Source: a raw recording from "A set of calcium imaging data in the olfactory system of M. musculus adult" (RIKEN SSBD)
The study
The dataset uses in vivo two-photon GCaMP imaging of sensory neurons, their axon terminals in olfactory bulb glomeruli, and mitral/tufted cells, to compare activity during nasal airflow (natural breathing, artificial sniffing or continuous flow) and during odors.

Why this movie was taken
It is one trial of a series on mechanosensory (airflow) responses, not chosen for what it shows. It films olfactory sensory neuron cell bodies in the epithelium of a living mouse; the site and an unnamed odor are inferred from a folder name. GCaMP (variant not recorded) brightens when calcium rises. Artificial sniffing runs at one cycle per 0.6 s (inferred). Stimulus times are not recorded; odor onset near 49 s is only inferred from sampled trials of the series. Both panels show the same 509 x 24 µm strip, 0.66 µm per pixel. Top: gray fluorescence, lightly smoothed. Bottom: dF/F against the 42-47 s mean, 3 µm blur: black no change, red +18%, yellow +48%, white +90% or more, blue -15%, cyan -30%. 282 frames, 0.106 s apart, each the mean of 3 scans, cover 30.0-59.8 s of a 60 s recording. No motion or bleaching correction; airflow may move the tissue.

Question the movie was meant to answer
Does fluorescence in these cell bodies change during artificial sniffing or around the inferred odor time, and if so where and when?

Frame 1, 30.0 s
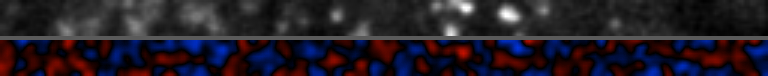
Olfactory sensory neurons are bipolar cells: each sends a dendrite with odor-sensing cilia into the nasal mucus and an axon to a glomerulus in the olfactory bulb. From other work, an odorant bound to its receptor activates Golf and adenylyl cyclase III, and cAMP then opens cyclic nucleotide-gated channels. Calcium entry there and a calcium-activated chloride current depolarize the neuron, and spiking brings more calcium into the soma, where GCaMP reports it. Some of these neurons also respond to airflow pressure, apparently through the same cAMP cascade, so this trial can ask whether sniffing alone, or the later presumed odor, raises somatic calcium.

At this moment the neurons show no coordinated response. A few compact somata stand out brightly against dimmer, hazier neighbors, but that could reflect more GCaMP, higher resting calcium or better focus, and does not by itself mean firing. The dF/F map is a mosaic of weak rises and falls that mostly do not follow cell outlines, as expected from noise or slight tissue movement. Because the reference period, 42–47 s, probably also falls within sniffing, a steady airflow-driven calcium level would cancel out. This frame therefore shows little difference from that later state, not proof of silence.

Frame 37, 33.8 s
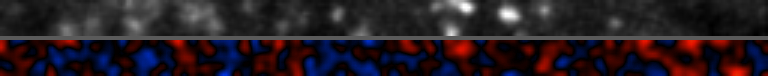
The sensory neurons still show no sustained calcium response between 30.0 and 33.8 s. The same somata keep their relative brightness, and the weak rises and falls rearrange within about half a second. In other recordings, calcium driven by receptor activation typically stays raised in an olfactory neuron's soma for a second or more, because clearance and GCaMP decay are slow, so a real response should persist within one cell outline.

Instead, the dim tissue brightens and fades with a period near the inferred 0.6 s sniff cycle. The clearest departures come near 32.5 s and, larger, at 33.7 s, when dim tissue across one half of the strip rises weakly while the brightest soma dims by about 6–8%; each has mostly gone within 0.2–0.3 s. That opposite behavior fits the epithelium shifting briefly in depth, probably pushed by the sniff airflow, better than many neurons firing together. The weak rises still present at 33.8 s are the end of the second shift. Small calcium changes locked to each sniff remain possible beneath it.

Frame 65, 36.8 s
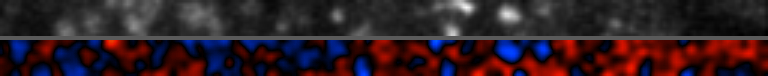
The sensory neurons still show no sustained calcium response; what recurs is probably the epithelium moving. At 36.8 s the brightest soma, its dimmer neighbor and parts of the nearby cluster lose fluorescence together, by about 14% in the first two, while the dim tissue around them and across the same half of the strip rises weakly. The bright soma looked normal half a second earlier, and its edges are now softer. A shift in depth explains both signs at once: in-focus somata slip partly out of the focal plane and haze from other depths enters it. Synchronous calcium loss in just the brightest cells is less likely.

This resembles the 32.5 and 33.7 s episodes, with weaker versions near 34.2 and 34.8 s. At 35.3 s the balance is reversed, with dim tissue slightly lower and the bright soma crisp. The back-and-forth keeps a period near 0.6 s, the inferred sniff cycle, so sniff pressure probably pushes the tissue; a few cycles move it much further than the rest, so something slower, perhaps breathing, may add to it. Small sniff-locked calcium signals could be hidden beneath it.

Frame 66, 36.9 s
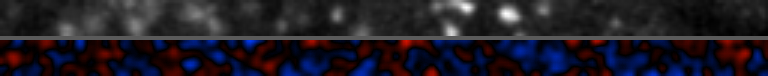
The sensory neurons return to their earlier appearance within a single frame, which strengthens the case that the 36.8 s episode was the epithelium moving rather than the cells signaling. The weak rise across the dim tissue of that half of the strip is gone 0.1 s later, replaced by a patchwork around or slightly below the reference level. Over the same step, the brightest soma regains its crisp edge and most of its lost fluorescence.

Calcium is a poor explanation for this speed. In other cells, GCaMP signals usually take several tenths of a second or longer to decay, and clearance from an olfactory neuron's soma adds to that, so a true rise across many neurons should still be fading here. Tissue slipping back into the focal plane could reverse both signs at once. Given the recurrence near the sniff period, a sniff pressure pulse probably supplied at least part of the push, though breathing may have enlarged it.

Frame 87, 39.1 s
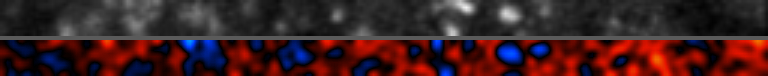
The sensory neurons show no sustained calcium response from 36.9 to 38.7 s. The epithelium shifts once in that time, at 37.8–38.0 s, when the brightest soma and its neighbor dim by about 10–15%, and by 39.1 s it has probably shifted again, more strongly than before. The brightest soma, its dimmer neighbor and parts of the nearby cluster lose fluorescence together and soften, as at 36.8 s, although all looked normal at 38.7 s. Dim tissue now rises across most of the strip, most strongly in the half that brightened before. Its low baseline exaggerates dF/F, so a little extra out-of-focus haze could produce the strongest patches, which match no clear soma.

The pairing of dimmed somata with brighter surroundings still favors a depth shift. A weak calcium rise in out-of-focus cells or processes could add to the haze, but would not explain the dimming. The large episodes at 36.8, 37.9 and 39.1 s are 1.1–1.2 s apart, with smaller ones between at the 0.6 s sniff cycle. Two pushes probably combine: each sniff moves the tissue a little, and a slower rhythm near 1.1 s, perhaps breathing, adds to some of them.

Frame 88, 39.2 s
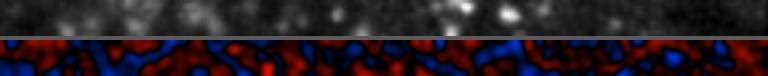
The epithelium has probably moved back toward its usual focal plane, so the 39.1 s change reads as tissue displacement rather than neurons responding. Within one frame the brightest soma and the nearby cluster sharpen and recover most of their fluorescence, while the widespread rise in the dim tissue breaks up into the usual weak patchwork. The strongest patch, which matched no clear soma, falls to around or slightly below reference.

This repeats the 36.8 to 36.9 s reversal after a larger excursion, and it weakens the earlier possibility that calcium in out-of-focus cells contributed: GCaMP would be expected to leave a fading tail, and none is visible. A weak deficit remains along one side of the brightest soma, extending into the tissue beside it, so the return may include a slight sideways offset. Breathing or a sniff pressure pulse could drive such a brief push, but the frames cannot separate them, and a small neural signal could still be hidden beneath it.

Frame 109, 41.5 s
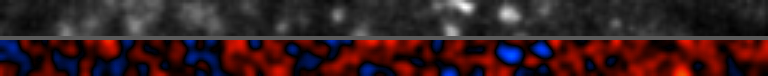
The sensory neurons still give no sustained calcium response, while the epithelium probably keeps being pushed in and out of focus. Two larger excursions appear, one at 40.4 s and a clearer one at 41.5 s. In the second, the brightest soma and its dimmer neighbor lose 12–15% of their fluorescence and soften while dim tissue rises across much of the strip. Between them, at 40.7 s, the brightest soma is crisp again and the dim tissue sits slightly below reference. A reversal within 0.3 s, passing below reference, suits back-and-forth movement better than slowly clearing somatic calcium. A spot at the upper edge that flashes at 39.3 s, in dim tissue with no clear soma, is gone 0.1 s later and is likewise too brief for GCaMP.

Smaller rises fall between the large ones, so the tissue moves on nearly every 0.6 s cycle, as expected if each sniff pushes it. The excursions at 39.1, 40.4 and 41.5 s are 1.1–1.3 s apart, probably because a slower rhythm such as breathing adds to some sniffs. Sniff-locked calcium changes therefore cannot be separated from motion here, but no soma accumulates calcium over these cycles.

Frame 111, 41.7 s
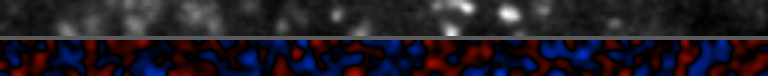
The sensory neurons settle back to their usual fluorescence within about 0.2 s, so the 41.5 s excursion also reads as the epithelium moving and returning, not as somatic calcium. Most of the return comes in the first 0.1 s: the brightest soma sharpens and regains its signal, its dimmer neighbor recovers, and the widespread rise in dim tissue breaks up. A weak deficit along one flank of the brightest soma and a faint rise in the tissue beyond it last one frame more, then fade by 41.7 s.

The one-sided deficit resembles that at 39.2 s and again suggests a small sideways offset as the tissue settles. The lingering rise follows no cell outline and is too brief to suggest slow GCaMP decay. No soma stays raised afterward, so the push, whether from breathing or a sniff pressure pulse, left no detectable calcium response, though a small one could be lost in the flicker.

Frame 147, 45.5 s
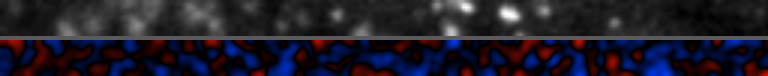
The sensory neurons stay at their usual fluorescence from 41.7 to 45.5 s, with no soma brightening and holding its rise. The brightest soma and the nearby cluster keep their shape and relative brightness, and the epithelium shows no excursion as clear as that at 41.5 s. At 43.8 s dim tissue rises weakly as the brightest soma dips by about 6%, and at 44.8 s it rises weakly in several places; both are gone in a few tenths of a second and are at most slight shifts.

The calm is relative. The 0.6 s movement continues, but the dim tissue swings by only about 1.3% either way, roughly half as far as just before, so the pushes are now adding up less. No sniff leaves a rise in any soma that builds over the following cycles, which argues against a large, slowly clearing calcium response to each sniff, though a small or steady one could escape. From 42 s the neurons are also being compared with a mean that includes these frames, so any calcium level held through this period would cancel out.

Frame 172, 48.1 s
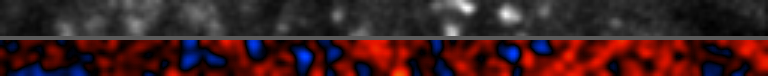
The sensory neurons show no sustained calcium response from 45.5 to 47.7 s, and at 48.1 s the epithelium has probably been pushed out of focus again. The brightest soma softens and loses about 10% of its fluorescence, as does its dimmer neighbor, and several isolated somata dim, while dim tissue rises broadly, most strongly in the half that brightened before. All of this appears within 0.2 s. The strongest rise lies in dim tissue beside a fading soma rather than inside a clear cell outline, so extra out-of-focus haze explains it better than neurons firing.

The change also comes about a second before the inferred odor onset, and it resembles the earlier excursions. An odor response is therefore unlikely, though that timing is uncertain and a weak calcium rise could add to the haze. Only a rise that persists once the somata sharpen would support calcium. The preceding period was not still: at 47.0 s dim tissue rose across the whole strip, with little dimming of the bright somata, and was back to reference within 0.2 s. That is too quick for GCaMP, so it was probably a smaller shift in the same 0.6 s series.

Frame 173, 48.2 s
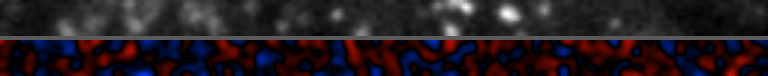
The sensory neurons return to near-reference fluorescence within one frame, so the 48.1 s change fails the test set for a calcium response: as the somata sharpen, the rise does not persist. The brightest soma and its dimmer neighbor regain a compact outline and most of their signal, and several isolated somata stand out again. Over the same 0.1 s, the broad rise in dim tissue breaks into the usual weak patchwork, and the strongest patch, beside a soma that had faded, falls almost to reference.

The epithelium has probably slipped back into its focal plane after a brief push from breathing or sniff pressure, as in the earlier reversals. A small calcium signal could still be hidden in the flicker. If the inferred odor onset near 49 s is right, the neurons approach it without a detectable raised response, so a later rise that fills somata and outlasts these brief pushes would be a credible odor response.

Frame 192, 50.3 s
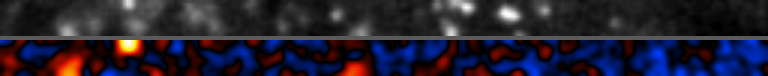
Three olfactory sensory neurons now show the first credible calcium response of this trial. One soma at the strip's upper edge begins to rise at about 48.4 s, reaches roughly 50% by 49.0 s and climbs for about two seconds to nearly 90% above reference at 50.3 s. Two somata at the lower edge start within about 0.3 s of it and rise less strongly and less steadily, to roughly 25–35%. All three outlast a movement-like episode at 49.3 s, when the brightest soma dims by 8% and the dim tissue rises, so they pass the persistence test that earlier changes failed. A sideways shift is unlikely to raise cells at opposite edges while the others keep their places.

The brightest soma and most neighbors do not join in. Such sparse activation suits an odor, since each neuron typically expresses one receptor type, and calcium probably accumulates as cAMP-driven depolarization triggers spiking. In three other trials of this field the same three somata start at 48.2–48.6 s, so a timed stimulus must drive them and chance spontaneous firing is very unlikely. The start slightly before 49 s fits an inferred onset that is only approximate. Without stimulus times, a switch in airflow remains possible.

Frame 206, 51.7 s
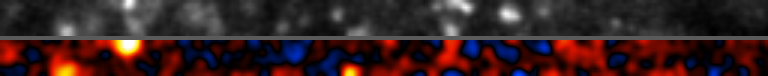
The three responding olfactory neurons hold their calcium rise and build on it. The upper-edge soma reaches the 90% limit of the dF/F scale at about 50.5 s and passes it, its saturated area growing until 51.1 s. The lower-edge soma nearer the end of the strip climbs from about 35% to roughly 55–65% at 51.0–51.5 s. The one nearer the middle gains less, averaging about 40% with a peak near 50% at 51.0 s. Three seconds after the start, calcium entry is probably still exceeding or matching clearance, perhaps because each sniff renews the odor stimulus. No sniff-by-sniff ripple is detectable in the somata, though GCaMP decay would smooth one.

The epithelium shifts at 50.7 s, when the brightest soma and its neighbor dim by about 11%, and again at 51.7 s, without interrupting the response. One edge of the bright cluster also rises, flickering but averaging about 10%, and a dim hazy spot beside it about 6%. Both places rise in other trials of this field too, so one or more weakly activated or out-of-focus neurons probably join. Recruitment remains sparse, consistent with odor selectivity, although airflow cannot be excluded.

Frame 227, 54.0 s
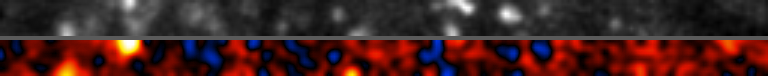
The three responding olfactory neurons keep their calcium raised, but the response has peaked and begins to fall. The upper-edge soma stays beyond the 90% limit, yet its unsaturated rim peaks near 51.8 s and has lost nearly a fifth of its rise by 54.0 s. The lower-edge soma nearer the end of the strip drops from roughly 57% around 51.5 s to about 42%. The one nearer the middle falls from about 40% to 25–30%. Non-responding somata do not fall with them, so bleaching is unlikely, and other trials of this field peak at the same time. Calcium entry now lags behind clearance, perhaps through adaptation: in other work, calmodulin acts on the cyclic nucleotide-gated channels and enables rapid adaptation (PMC12549891). Weaker odor drive would look the same.

The soma nearer the middle also flickers with the tissue: it reads about 25% at 52.5 s, when the brightest soma is crisp, and about 39% at 54.0 s, when that soma softens and dim tissue rises. Movement therefore rides on a real, fading calcium rise. The larger excursions at 51.7, 52.9 and 54.0 s are 1.1–1.2 s apart, with smaller ones between at the sniff cycle, as expected if breathing adds to sniff-driven motion.

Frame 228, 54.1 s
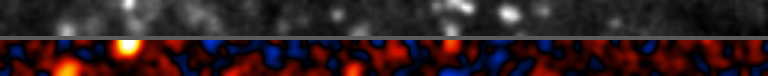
The epithelium has probably slipped back into focus, and the three responding olfactory neurons stay raised once it does, which separates their calcium response from the movement. Within 0.1 s the brightest soma sharpens and regains most of its signal. Over the same step the broad rise in dim tissue breaks into weak patchwork; several dim patches with no clear soma go from about 25% above reference to within a few percent of it, too fast for GCaMP decay.

The upper-edge soma still sits at or above the 90% limit. The lower-edge soma nearer the middle drops from about 40% to about 25%, showing that movement inflated its peaks, while the one nearer the end stays at about 40%. Their remaining signal fills compact somata and probably reflects continuing calcium entry. A weak rise at the bright cluster's edge survives the return to focus, so movement alone does not explain it; a weakly responding neuron there is likely.

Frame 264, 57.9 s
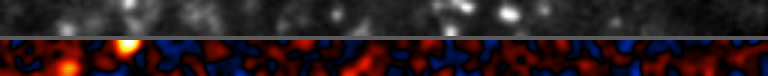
All three responders keep some calcium, but each is slowly losing it. The upper-edge soma still reads near the 90% limit at 57.9 s, more than nine seconds after it began, yet its saturated area shrinks to less than half and its unsaturated rim keeps falling, so a decline is under way above the limit. The lower-edge soma nearer the end of the strip eases from about 40% to roughly 35%, most of its loss having come before 55 s. The one nearer the middle slips from about 22% to roughly 15%, close to the surrounding flicker. The brightest soma is crisp in most of these moments; a movement at 56.3 s, when it dims by about 5–7% and dim tissue rises, passes within 0.2 s.

The weak rise at the bright cluster's edge and beside it has faded to within a few percent of reference since about 55 s. The shared but unequal decline suggests partial adaptation or falling odor drive, with the weaker responders fading soonest. Receptor sensitivity may differ between the cells, but without an odor offset time, slow calcium clearance after the odor ended cannot be excluded.

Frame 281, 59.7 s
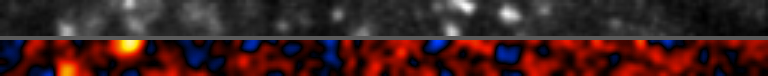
The upper-edge olfactory neuron continues to lose calcium, eleven seconds after its response began. Its saturated core shrinks after 58.2 s and is gone by 59.2 s, leaving the soma near 70% at 59.7 s, when movement exaggerates the dip. The slow fall of its rim, already under way since about 52 s, shows that this is more than movement. Partial adaptation, weakening odor drive or slow clearance after the odor could cause it. The lower-edge soma nearer the end of the strip holds around 35%. The one nearer the middle keeps only a faint rise, averaging about 13–15%, so its fading has slowed rather than reached baseline.

At 59.7 s the brightest soma dims and softens while dim tissue rises across the half that brightened before, so the epithelium has probably shifted again. The trial therefore nears its end with sparse activation that began near the inferred odor time and is declining. Before that, no persistent sniff-driven response was detectable, although movement on each sniff and the sniffing-period reference could hide one.

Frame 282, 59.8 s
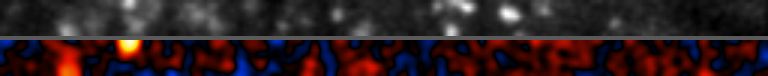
The epithelium has probably slipped back into focus, and the responding olfactory neurons end the recording still raised. Within 0.1 s the brightest soma sharpens and regains its signal, while the broad rise in dim tissue breaks up. Several dim patches with no clear soma go from about 20–23% above reference to within a few percent of it, too fast for GCaMP decay.

The upper-edge soma recovers from about 70% to just above 80%, so movement explains part of its dip at 59.7 s, but it stays below the level it held before 58.7 s and ends with roughly two-thirds of its peak rise. The lower-edge soma nearer the end of the strip keeps about 65% of its peak, at roughly 30–35%, while the one nearer the middle keeps little more than a third, close to the flicker. Calcium entry has therefore probably lagged slightly behind clearance since the peak near 52 s. That fits partial adaptation with odor still present, or slow clearance after it left; an airflow contribution cannot be excluded and no full recovery was filmed.

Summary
Olfactory sensory neurons convert odor binding at their cilia into depolarization. From other work, cAMP opens cation channels, a calcium-activated chloride current amplifies the response, and spiking raises somatic calcium, which GCaMP reports. Some of these neurons also respond to airflow pressure.

From 30.0 to 48.2 s, no soma showed a sustained calcium rise. Instead, the epithelium probably moved in depth on most sniffs: bright somata dimmed as dim tissue rose, with a period of 0.60 s that matches the inferred sniff cycle. A second rhythm near 1.1 s, perhaps breathing, made some pushes larger, as at 36.8, 39.1, 41.5 and 48.1 s. Each reversed within a few tenths of a second, too fast for GCaMP decay.

From about 48.4 s a soma at the upper edge brightened, climbed for about two seconds past the 90% limit of the scale, peaked near 52 s and then slowly lost about a third of its rise. Two lower-edge somata rose with it: one peaked around 55–60% and settled near 35%, while the one nearer the middle peaked around 40–50% and faded to about 13%. A still weaker rise beside the bright cluster faded by about 55 s. Most neighbors did not respond. This sparse, lasting activation suggests odor-driven calcium entry that at first outpaced clearance, but the stimulus is unconfirmed.

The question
Around the inferred odor time, yes. Fluorescence clearly rises in one upper-edge soma, moderately in a lower-edge soma toward the same end, and less in a third nearer the middle, all starting between 48.4 and 48.8 s. The rises survive refocusing at 54.1 s and persist, reduced, at 59.8 s. In three other trials of this field the same three somata start at 48.2–48.6 s and peak near 51–52.5 s, so a timed stimulus drives them. Its identity as odor remains inferred, because no stimulus times are recorded.

For artificial sniffing, fluorescence does change on each cycle, by about 2% in the dim tissue and with opposite sign in the bright somata, which points to movement rather than calcium. No persistent somatic response is detectable before 48.2 s. Small sniff-locked signals, or a steady airflow response cancelled by the 42–47 s reference, cannot be excluded.

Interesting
1. The responders rise together but decline unequally: the two stronger somata keep about 65% of their peak after eight seconds, the weakest little more than a third, and other trials repeat this. Receptor sensitivity, adaptation or calcium clearance may differ between cells. I am confident of the decline, not its cause. Timed odor pulses at several concentrations, with raw traces and recovery filmed, would test this.

2. The brightest resting soma does not join the response, while the strongest responder starts as part of a dim, hazy area, in this trial and in three others. Resting brightness may reflect GCaMP level, focus or resting calcium rather than readiness to respond, and dF/F favors dim cells. A calcium-independent co-label and an odor panel would help.

3. The tissue's 0.60 s movement keeps the same timing in all four trials, as expected for a machine-driven sniff, whereas the slower rhythm varies from 1.10 to 1.19 s between trials, as expected for the animal's own breathing. I am confident of the sniff link, less of the breathing one. Simultaneous pressure and breathing records and a calcium-insensitive label would separate movement from mechanosensory calcium.

